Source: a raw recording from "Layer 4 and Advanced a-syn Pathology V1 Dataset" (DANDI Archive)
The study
Alpha-synuclein preformed fibrils, which seed Lewy-like aggregates, were injected into mouse primary visual cortex (V1). Neuronal calcium was then imaged in living mice, in layer 4 at 3-6 months after injection and, in another mouse line, at a later stage of pathology.

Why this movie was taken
It is one of many runs, with spontaneous activity or visual stimulation, collected to follow neuronal activity after injection. This is a spontaneous run at 4 months in a Scnn1a-Cre:GCaMP8s mouse; whether it received fibrils or was a control is not stated. Two-photon imaging shows GCaMP8s, mainly in layer 4 excitatory neurons, which brightens when they fire; aggregates are not labelled. Left: fluorescence at fixed contrast. Right: dF/F against each pixel's 30th percentile in this clip, black 0% to white +55%; fine speckle is noise and embossed edges are motion. Imaged at 10 Hz, four raw frames averaged per frame (0.4 s), so brief events are blurred in time. The clip covers 59.6 s from the middle of a longer run (raw frames 1724-2323 of 3000), rigidly aligned. Spatial scale is not recorded; the view may be rotated or mirrored.

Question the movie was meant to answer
What spontaneous activity, if any, do the labelled V1 neurons show in this minute, and how is it distributed across cells and time?

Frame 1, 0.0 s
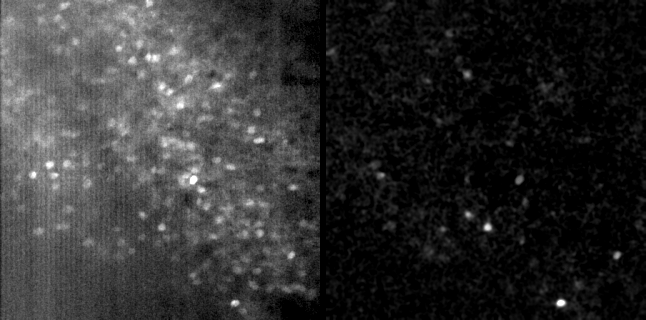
The tissue is a sheet of excitatory neurons in mouse V1, mainly layer 4 cells, which normally receive visual input from the thalamus, amplify it through local recurrent synapses, and pass it to the upper layers while inhibitory interneurons restrain them. When one of these cells fires, calcium enters through voltage-gated channels and binds GCaMP8s, so its soma brightens and then fades as calcium is cleared. Alpha-synuclein is normally a presynaptic protein; in other work, fibrils recruit it into aggregates that can disturb synapses and excitability. This run asks how the cells fire without a visual stimulus. With treatment unstated and aggregates unlabelled, it cannot by itself tie activity to pathology.

At this moment activity is sparse. Dozens of somata are visible by resting fluorescence, but only about half a dozen stand clearly above their own baseline, strongest in one cell at the lower edge and another below the centre. These cells are scattered among quiet neighbours, which argues against a population-wide burst right now. Resting brightness is a poor guide to firing: many bright somata show no dF/F, and the brightest, near the centre, is only moderately raised, probably because indicator level and resting calcium differ between cells. One frame cannot show whether the active cells' calcium is rising or decaying.

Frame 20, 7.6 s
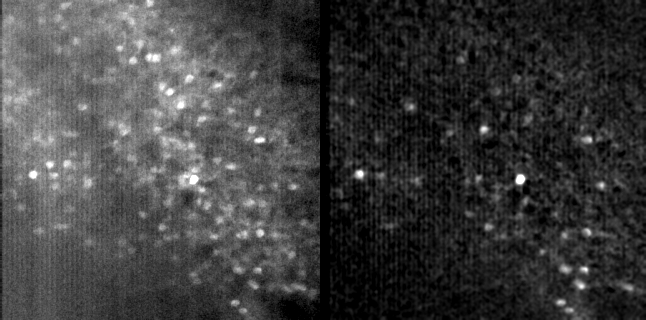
The neurons first fire singly and out of step, then many become active within about two seconds. The lower-edge cell's calcium falls steeply by 1.6 s, so it was caught near the end of a burst, but it rebounds at 2.4 s and again at 3.6 s, which points to repeated short bursts. The cell toward the lower right was still rising at first, peaking as the other fell and then fading over several seconds. By 5.2 s only weak signals remain.

At 6.4 s a weak dF/F rise spreads through the tissue between somata, and several cells brighten. The brightest central cell is intense by 6.8 s, with a few lower-edge and lower-right cells. By 7.6 s the far-left cell and more lower-right cells have joined, yet most somata stay near baseline. This looks like partial recruitment, probably by shared input or an arousal change, with the diffuse rise reflecting dendrites and axons. The tissue shifts sideways only from 7.2 s, after the central and first lower cells had fired, so movement cannot have created those responses; it could still inflate the weaker signals at 7.6 s.

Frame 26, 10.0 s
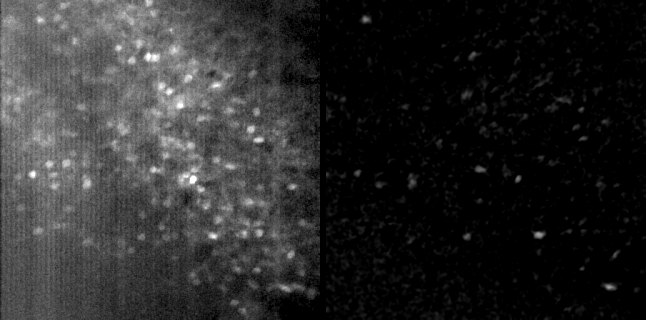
The first group of neurons stops driving and its calcium clears while a second, largely different set is recruited about a second later. The brightest central cell and the far-left cell hold high dF/F through 8.0 s, then fall to weak signals by 10.0 s, consistent with a burst ending and GCaMP8s signal decaying. At 8.8 s a cell up and left of the centre flashes and is almost gone by 9.6 s, and a cell just left of the centre joins for under a second. A cell below and right of the centre starts then, peaks at 9.2 s and is still fading at 10.0 s; one near the top left stays moderately raised. These staggered responses suggest successive small ensembles, probably driven by fluctuating shared input, rather than one population burst.

The diffuse signal drops at 8.4 s by roughly 7-16% across the cell-rich band and toward the right, but by 3% or less in the soma-poor lower left, and its return at 8.8 s has the same distribution. A uniform brightness change would not spare that region, so neuropil remains the likelier source, though slight tissue movement around these moments may contribute. By 10.0 s the sheet is again nearly quiet.

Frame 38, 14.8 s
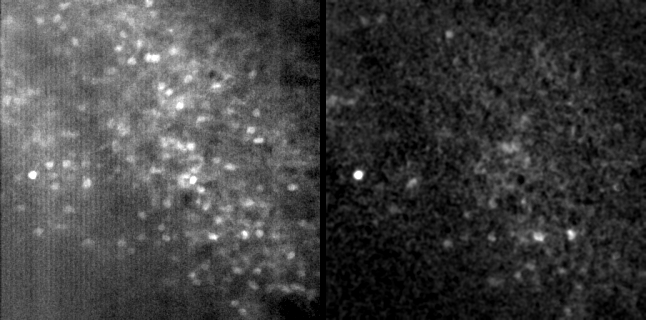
One neuron fires almost alone while the rest of the sheet stays quiet, and then a broader recruitment begins. The far-left cell, weak at 10.8 s, is intensely bright by 11.6 s and remains so through 14.8 s. GCaMP8s has a half-decay time of about 0.2 s in mouse brain [PMC10060165], so repeated firing probably keeps its calcium high. The centre of the soma is saturated on this scale, but its dimmer rim waxes and wanes without a steady decline, which also fits renewed bursts. Its nearest neighbours show little, so its drive is probably cell-specific. A weak rise in the lower group at 11.6 s is mostly gone by 12.4 s, and an upper cell starts at 13.2 s, peaks near 14.0 s and fades.

At 14.8 s two cells below and right of the centre brighten, one of them the cell that peaked at 9.2 s, with a weaker cluster near the centre. The brightest central cell does not join, so membership differs from 7.6 s. The diffuse rise is strong in the cell-rich band and almost absent at the lower left, and the tissue shows no sideways shift, which favours neuropil input.

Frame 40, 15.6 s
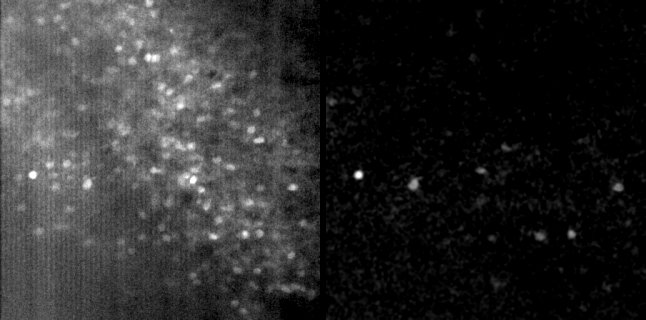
The recruitment passes within less than a second, and a few neurons join late as others fade. A far-right cell and one just left of the centre light up at 15.2 s and are weaker but still raised at 15.6 s. Of the two cells below and right of the centre, the right-hand one is strongest at 14.8-15.2 s and then drops, the other dims, and the central cluster almost disappears, as expected once firing slows and calcium is cleared.

A cell to the right of the far-left neuron climbs throughout. Because it rises while the background falls, its activity is the most secure here. The far-left neuron stays high, probably still firing; its late-rising companion could share input, but the somata between them remain quiet.

The diffuse signal collapses across the cell-rich band while the soma-poor lower left changes by only 1-2%. The tissue has not shifted and its fine structure still matches the quiet frames, so fading neuropil activity is the likelier cause. Somata overlap this neuropil, so part of their decline is its loss.

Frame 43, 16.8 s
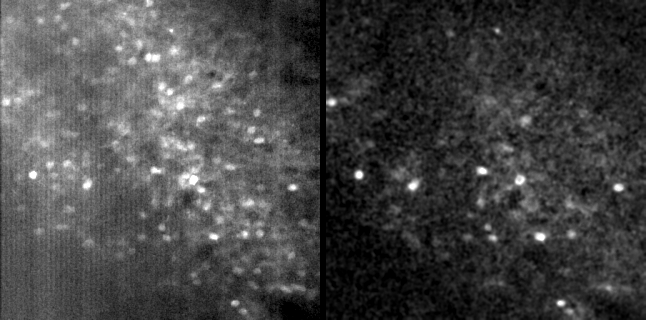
The network re-engages after only a brief lull, with neurons joining one after another over about a second. The cell just left of the centre rises first, climbing from 16.0 s to a strong signal at 16.4 s. By then one cell at the lower edge has switched on, and one at the upper left edge, faintly active at 15.2 s, has strengthened. The brightest central cell joins only at 16.8 s, as a ring, consistent with GCaMP8s being largely excluded from the nucleus. Of the pair below and right of the centre, the left-hand cell rebounds strongly to 16.8 s while its partner, the stronger at 15.2 s, recovers little, so shared drive does not fix how strongly each cell fires. The far-right cell also regains calcium; the far-left neuron and its companion stay high, probably still firing.

The 15.6 s decline was therefore a pause, not the end of the recruitment. The diffuse signal grows mostly across the cell-rich side and hardly at the lower left, fitting rising neuropil input, and no sideways shift of the tissue accompanies it.

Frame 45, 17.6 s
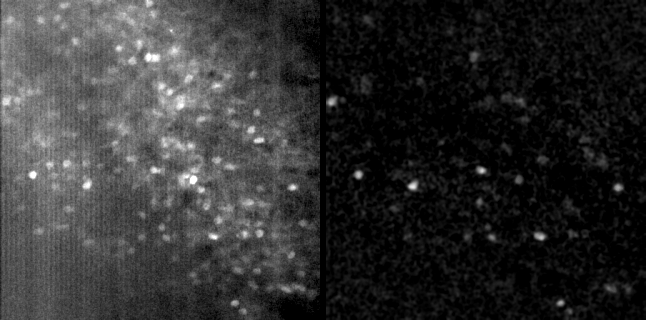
The second recruitment now winds down without handing over to a new strong group: the driven neurons dim together, but at different rates. The brightest central cell, the last to join, loses most of its dF/F by 17.6 s, so it probably fired only a brief burst. The cell just left of the centre, the left-hand cell of the lower pair and the far-right cell fall more slowly and remain clearly raised, which fits larger calcium loads or some continued spiking. The far-left neuron finally dims a little after about six seconds of strong signal, while its companion holds up best and is probably still firing.

The diffuse signal collapses again, by 8-18% across the cell-rich side but scarcely at the lower left, without a detectable shift or loss of fine structure. Neuropil input that the driven cells share is therefore probably fading. Because somata overlap that neuropil, it exaggerates their common decline, so the differences between cells are more trustworthy than the common drop. Faint new patches above and right of the centre are too weak to call recruitment.

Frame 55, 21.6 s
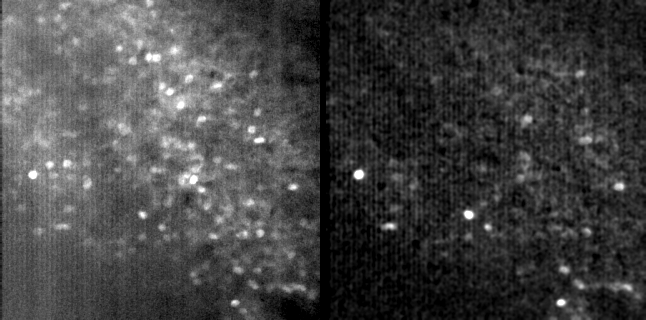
The earlier recruitment drains away over about three seconds, and then a new, largely different set of neurons switches on by 21.6 s. The far-left neuron's companion falls to about half by 18.8 s, so the earlier guess that it was still firing holds only briefly. The left-hand cell of the lower pair rebounds at 18.0-18.4 s, then clears by 20.4 s. The far-left neuron instead dims until 19.2 s and jumps back to the top of the scale from 19.6 s, which points to renewed firing rather than one slow decay. Two cells near the lower edge brighten in turn, one at 20.0 s and the other at 20.4 s, and weaken by 20.8 s, a short local event in an otherwise quiet sheet.

A cell below and left of the centre, only faintly raised at 20.4 s, becomes intensely bright from 21.2 s, while the lower-edge and far-right cells re-engage. Their strength argues for real spiking. The weaker patches and the bright strip at lower right are less secure, because the tissue shifts sideways from 21.2 s. If the mouse moved, accompanying arousal could contribute to the recruitment, but behaviour is not shown.

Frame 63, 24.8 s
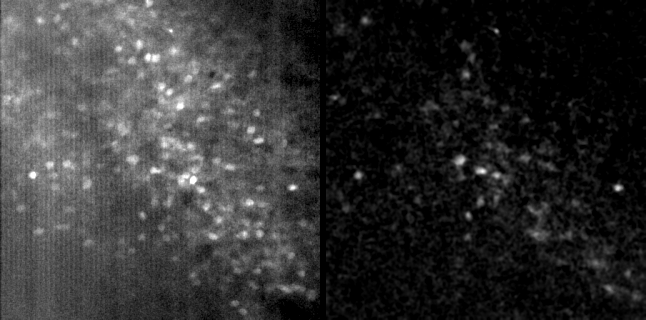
The network widens its recruitment briefly, then hands over to a small group near the centre. At 22.0 s cells right of the centre and toward the upper right join the firing, as does the far-right cell's left neighbour. Most dim by 22.8 s, although tissue displacement probably inflates this peak. The cell below and left of the centre and the lower-edge cell also lose their signals, as expected when firing stops and calcium is cleared.

The far-right neuron fires again: it weakens at 22.8 s, peaks at 23.2 s, and stays intense at 23.6 s as the background collapses, so its activity is secure. It then decays, while the far-left neuron fades over about two seconds, ending its renewed firing.

A cell just left of the centre is active from 23.2 s, and another farther left strengthens by 24.8 s against a dark background. This fits small, shifting ensembles, though a slow focus change could exaggerate the switch in membership.

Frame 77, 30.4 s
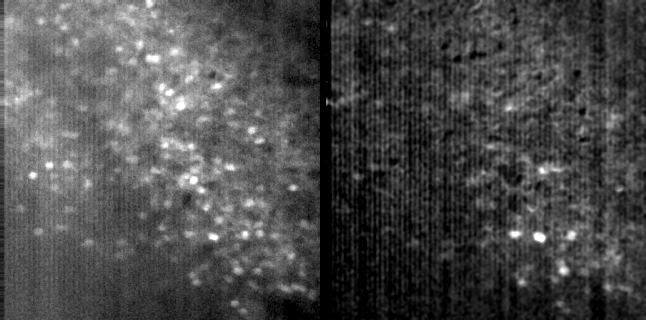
The network's activity shifts from the central group to neurons in the lower right, and a new trio then fires strongly there. The cells just left of the centre stay active to 25.6 s, when two more brighten to their right, but by 26.8 s nearly all have cleared most of their calcium. A lower-left cell and several lower-right cells are then raised; the former fades by 29.6 s. A lower-edge cell and the far-right neuron brighten again at 28.4 s within a brief diffuse rise, so modest repeated firing rather than slow decay alone keeps the lower-edge cell visible.

Of three neighbouring somata below and right of the centre, the left-hand one starts at 30.0 s, before the tissue moves. By 30.4 s its two neighbours brighten sharply, along with another just below them. Their compact signals, with the middle soma also brighter in fluorescence, suggest real spiking, probably under shared local drive. However, the clip's largest sideways shift coincides with 30.4 s, producing the stripes and dark patches, so the weaker rises are insecure. Movement-related arousal could contribute, as suggested at 21.6 s, but the brightest central cell shows no recruitment.

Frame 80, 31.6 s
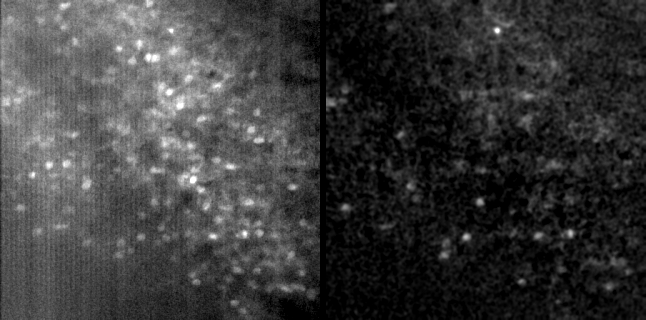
The lower-right trio stops firing together and its calcium clears at different rates, while a scattered set of other neurons becomes active. The left soma of the trio loses most of its signal within about 0.8 s. The middle one, the strongest, fades gradually but is still raised at 31.6 s. The right one dims and then holds, so it probably adds a few late spikes. The cell below them and a pair farther up fade too. The middle and right somata stay visible after the stripes largely disappear, which strengthens the earlier reading of real spiking, at least for those two.

A cell below and left of the centre appears at 31.2 s and persists. An upper cell climbs from 30.8 s and is sharply bright at 31.6 s, with a few more cells in the lower left and at the far left. They are widely spaced, so no local cluster drives them. The tissue shifts back by 31.6 s, so a position or focus change could account for some of this apparent handover; the compact upper cell, which climbs steadily while the tissue returns, is the best candidate for new firing.

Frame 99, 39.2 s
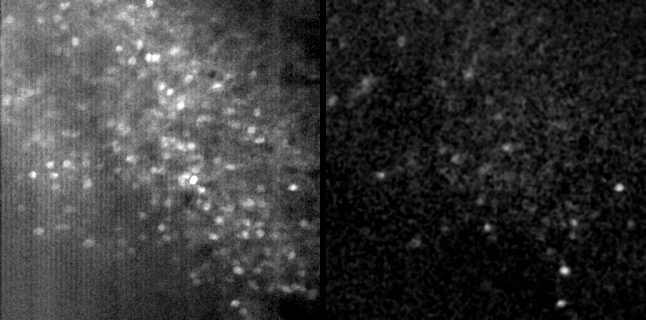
The network falls almost silent, a single lower-left neuron fires, a small dispersed ensemble follows, and activity is then reduced mainly to one persistent neuron before two others join. By 32.8 s the scattered cells of 31.6 s have lost their signals along with the diffuse background; a brief burst could clear that fast, though the tissue had only just settled.

The lower-left cell flashes strongly at 33.2-33.6 s in an otherwise dark sheet; the tissue shifts slightly, but its signal outlasts the shift and fades over about two seconds, which supports real spiking. The far-right neuron and the cells just left of the centre start at 33.6 s and are strong by 34.0 s with two lower-right cells, so the ensemble forms as the lower-left cell declines. The central pair fades slowly through 36.8 s as calcium clears. The far-right neuron stays bright from 34.0 s to 39.2 s, peaking near 36.0 s and never falling below about 35% dF/F. With a sensor this fast, it probably keeps spiking, on cell-specific drive or excitability.

A lower-right cell is briefly active around 38.0 s. From 38.8 s two cells near the lower edge brighten strongly, in raw fluorescence too, which supports real firing. The weak diffuse rise with them is less informative.

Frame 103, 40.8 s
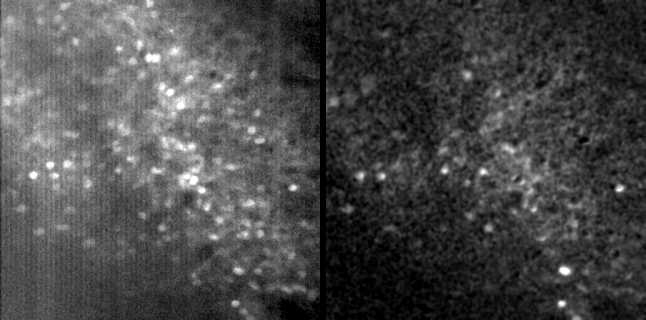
The network settles for about a second, then re-engages broadly within a single 0.4 s step. From 39.6 s to 40.4 s the two lower-edge cells dim, the lower one most, as calcium clears; the far-right neuron weakens but never disappears, consistent with sparse continued firing. An upper cell strengthens at 40.4 s, ahead of the wider event.

At 40.8 s both lower-edge cells rebound strongly, pointing to a second burst. The far-left neuron switches on, and a soma close beside it, weakly active at 39.2 s, re-brightens; the far-left neuron's more distant companion of 15-18 s stays near background, so old pairings do not simply return. Two cells just left of the centre join. Such widely spaced partners suggest shared input rather than spread from one local group, though most somata remain weak. The diffuse rise is strongest in the cell-rich band and slight at the lower left, fitting neuropil input. Paired bright and dark edges around the brightest central cell reveal slight tissue displacement, so its recruitment cannot be judged, and weaker nearby signals are insecure.

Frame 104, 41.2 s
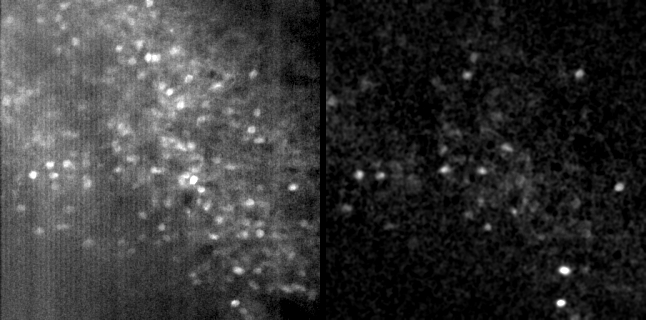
The neurons recruited at 40.8 s stay active as a sparse, widely spaced ensemble while the diffuse signal around them collapses. The lowest cell, the far-left neuron and the more leftward of the pair left of the centre grow brighter as the background falls, so their calcium is probably still rising with continued spiking. The other lower-edge cell, the soma beside the far-left neuron, the far-right neuron and the upper cell also remain raised, which strengthens the earlier reading of shared recruitment. Slow calcium clearance alone could sustain some of these signals.

A cell toward the upper right now stands out clearly, also brightening in raw fluorescence, so recruitment continues although most somata remain quiet. With the displacement edges gone, the brightest central cell shows only a faint ring, indicating weak recruitment at most. Residual haze to its right and below may be neuropil activity. The diffuse loss is about 8-14% on the cell-rich side and close to nothing at the lower left, so fading neuropil explains it better than a uniform brightness change, with the tissue settling back perhaps adding a little.

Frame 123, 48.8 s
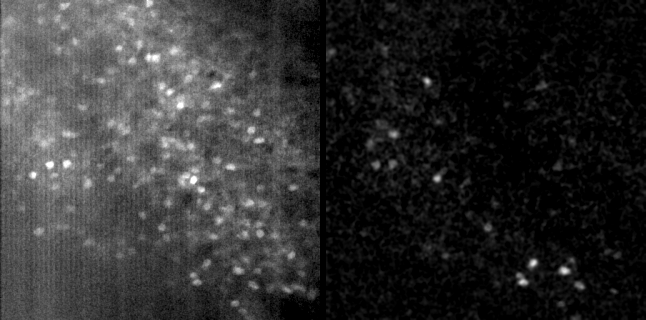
The earlier dispersed ensemble winds down with one last rebound, and activity passes to a lower-right cluster, with some cells on the left side joining. The lowest cell clears within about a second. At 42.8-43.2 s the far-left neuron, the persistent lower-edge cell, the far-right neuron and the upper cell brighten again with a diffuse rise along the cell-rich band. The tissue shifts then, so weaker rises are insecure, but the far-left and upper cells stay raised after it settles, suggesting another burst. The far-right neuron fades by 44.8 s. A soma just below and left of the brightest central cell switches on at 43.6 s, stands out almost alone at 44.4 s, peaks at 45.2 s and decays over about two seconds.

From 44.8 s lower-right neighbours join one after another, and by 46.4 s several are raised. The strongest stays bright to 48.8 s, so it probably keeps firing. The persistent lower-edge cell and a close pair nearly lose or weaken their signals at 47.6 s but rebound by 48.8 s against a dark background. Repeated bursts under partly shared local drive would explain this, although a small focus shift could mimic it.

On the left, one cell stays raised from 44.4 s and others appear by 48.8 s. Because background there also exceeds that on the right, uneven focus change may favour them. The brightest central cell shows no strong recruitment.

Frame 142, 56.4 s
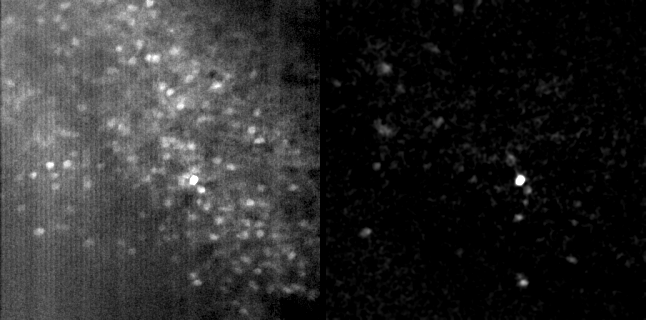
The network finishes the lower-right event, goes nearly quiet, then recruits a short chain of neighbours that ends in one strongly driven neuron. The lower-right cluster strengthens and gains members by 50.0 s, although tissue displacement at 49.6-50.0 s makes the weaker additions insecure. An upper-left cell fires alongside it until about 51.2 s. By then most of the cluster's calcium has cleared, and by 52.8 s few somata stand out. The close lower-edge pair is only weakly raised then but rebounds at 54.0 s against a dark background, supporting the earlier reading of repeated bursts.

Three somata just below the brightest central cell then switch on in order toward it: the lowest from about 53.6 s, the middle one from 54.4 s and the nearest at 54.8-55.2 s. The central cell joins last, at 55.2 s, with a lower-left cell also active. The tissue shifts only at 55.2 s, so movement cannot explain the earlier rises. This order could reflect local excitation passing between connected neighbours or staggered common input. By 56.4 s the three partners have dimmed, while the central cell is intensely bright, in raw fluorescence too. It is therefore probably still spiking, and the long lapse in its recruitment has ended.

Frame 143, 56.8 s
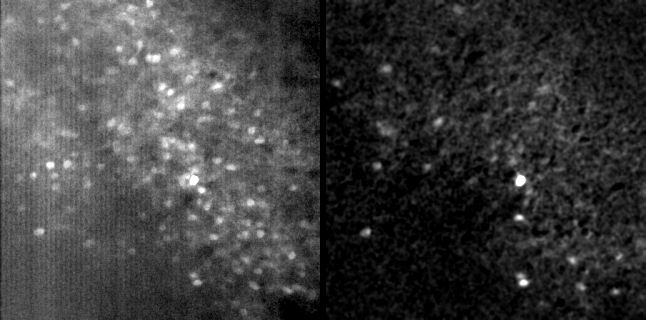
The central neuron keeps its high calcium while at least two cells below it are driven again, so activity is no longer narrowing to a single cell. The brightest central cell stays at the top of the dF/F scale, consistent with continued spiking, although 0.4 s is too short to rule out slow GCaMP8s decay. A soma farther below it, probably the lowest of its three former partners, rebounds sharply, while the two somata between them sink into the background. The lower-edge pair also strengthens, mainly its lower member, adding another likely burst to its earlier series. Recruitment therefore skips cells lying between active ones, which points to selective input or differing excitability rather than spread from neighbour to neighbour.

Several lower-right somata and the tissue across the cell-rich side rise weakly. Neuropil input could contribute, but new dark patches there indicate displacement or a focus change, so only the strong, compact rises are secure.

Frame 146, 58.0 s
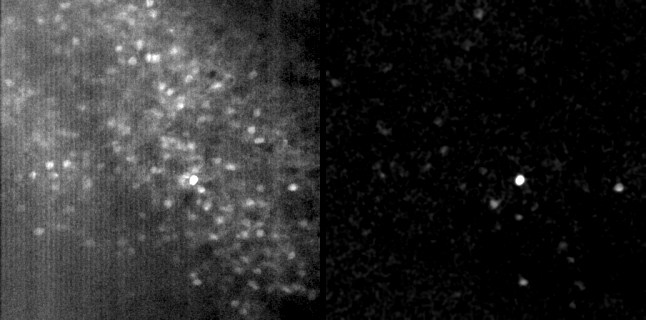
The sheet falls quiet around the central neuron, while two other cells fire late as the common activity drains away. The brightest central cell stays at the top of the scale from 56.4 s to 58.0 s even as the background collapses, so continued spiking is more likely than decay from one brief burst. Its dimmer rim, which is not saturated, is strongest at 57.2 s and has begun to weaken by 58.0 s, partly because the surrounding neuropil signal falls.

Its lower partner, the lower-edge pair and the lower-left cell fade together, as expected when firing stops and calcium is cleared. Against this trend, the far-right neuron switches on by 57.6 s, brighter in raw fluorescence too, and is only slightly weaker at 58.0 s. A soma below and left of the central cell, faint at 57.2 s, peaks at 57.6 s and then dims. Their wide spacing and opposite direction to the background make these responses secure and probably cell-specific.

The diffuse loss is about 10-16% over much of the cell-rich side but almost nil at the lower left, so it is not a uniform brightness change. Fading neuropil probably accounts for most of it, with slight settling of the tissue after 56.8 s.

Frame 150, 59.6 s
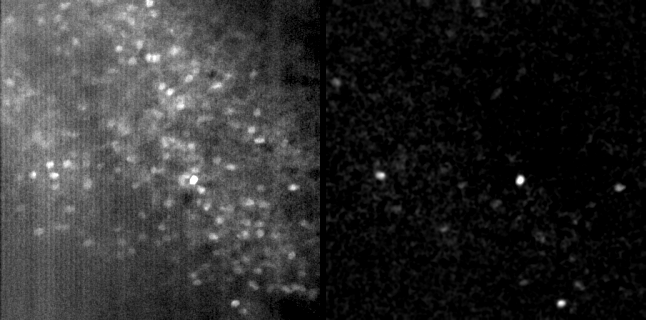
The network ends the clip with a few widely spaced neurons firing on separate schedules while almost all others stay quiet. The brightest central cell remains at the top of the dF/F scale, now for over three seconds, far longer than the sensor's decay, so repeated spiking is likely. The dimmer rim of its soma has weakened progressively since 57.2 s, so its firing is probably slowing. One soma in the far-left group, the neighbour of the far-left neuron that was active at 40.8 s, switches on by 58.4 s and holds. The far-right neuron, fading at 58.0 s, brightens again to a peak at 58.8-59.2 s and drops by 59.6 s, which suggests a second burst. A lower-edge neuron is faint at 58.4 s and strong by 59.2-59.6 s, in raw fluorescence too, while the nearby lower-edge pair keeps clearing its calcium.

A lower-right haze at 58.8-59.2 s may be neuropil input or uneven focus; the compact cells outlast it, so their activity is secure. Across this minute, spontaneous firing is sparse and shifting, with brief partial recruitments and a few repeatedly active cells. Without a known treatment, it cannot be tied to alpha-synuclein pathology.

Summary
These V1 neurons, mainly layer 4 excitatory cells, combine thalamic and recurrent input under inhibitory restraint. Firing admits calcium, which GCaMP8s reports. Through this minute most somata stayed near baseline while small groups fired and cleared their calcium. Scattered single cells (0.0 s) gave way to partial recruitments at 6.4-10.0 s and 14.8-18.4 s, the second including a far-left neuron already active since 11.6 s. Further groups appeared at 21.2-22.4 s, around a lower-right trio at 30.4 s, as widely spaced ensembles at 34.0 s and 40.8-43.2 s, and in a lower-right cluster at 44.8-50.4 s. Near-quiet intervals separated several of these. After three somata below it had fired in turn (53.6-55.2 s), the brightest central cell stayed strongly raised to the end, with a few distant neurons firing on separate schedules. A diffuse signal rose with several recruitments, strongly in the cell-rich band and hardly at the soma-poor lower left. It probably reports neuropil, whose activity is coherent over long distances in V1 [PMC5519560]. Shared drive, probably arousal or recurrent input, could open these recruitments, while each cell's inputs and excitability set whether and how long it fired. Tissue displacement probably exaggerates some synchrony.

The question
The movie answers this partly. Clear spontaneous activity is present: it is sparse, intermittent and uneven across cells. Of roughly 330 detectable somata, no more than about 6% stood 15% dF/F above their surroundings in any frame, and about a quarter did so in at least two frames, so no frame shows a population-wide somatic burst. Compact rises at 0.0, 16.8, 48.8 and 59.6 s show scattered or locally clustered firing amid quiet neighbours. Membership shifts, but some cells return: a lower-edge neuron is active at 0.0, 16.8, 21.6, 41.2 and 59.6 s. The degree of synchrony is uncertain, because stripes and dark edges, as at 30.4 s, mark displacement during several recruitments. Spike counts, very brief events and sustained differences hidden by the within-clip baseline are not measured. In another fibril model, layer 2/3 cells of somatosensory cortex became more active and synchronous [PMC8643497], but nothing here separates fibril effects from normal activity.

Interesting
1. Recurring partners. Two neighbours below and right of the centre are active together at 14.8 s and again at 30.4 s. Across the minute their signals correlate at 0.57, above 99% of time-shifted pairings (0.32), whereas the third cell of 30.4 s correlates with neither. The pair may share input or connections. Confidence is moderate to low, since the pair was chosen after seeing it; test correlations over all runs of this field, then paired optogenetic mapping.

2. Prolonged single-cell activity. The far-left (11.6-17.2 s, again 19.6-23.6 s), far-right (34.0-39.2 s) and central (55.2-59.6 s) neurons stay raised for seconds, far beyond the sensor's 0.2 s half-decay [PMC10060165], suggesting repeated spiking from high excitability or weak inhibition. Confidence is moderate; saturation hides the peaks, and the central cell is already weakening by 59.6 s. Use 10 Hz traces, unsaturated scaling and cell-attached recording, comparing known fibril and control mice.

3. Recruitment with and without tissue movement. Sideways displacement accompanies activity at 7.2-8.0, 21.2-22.8, 30.4-31.2, 42.8-43.2, 49.6-50.0 and 55.2 s, so arousal or locomotion may drive some firing. Yet the 14.8-18.4 s recruitment has none, central and lower cells fire before the 7.2 s shift, and a shift at 52.0 s recruits few cells. Movement is therefore neither necessary nor sufficient. Confidence in that is moderate, but low for causation, since movement creates false dF/F and motion in depth is not measured. Record running and pupil size, and add a calcium-insensitive red label to correct for motion.

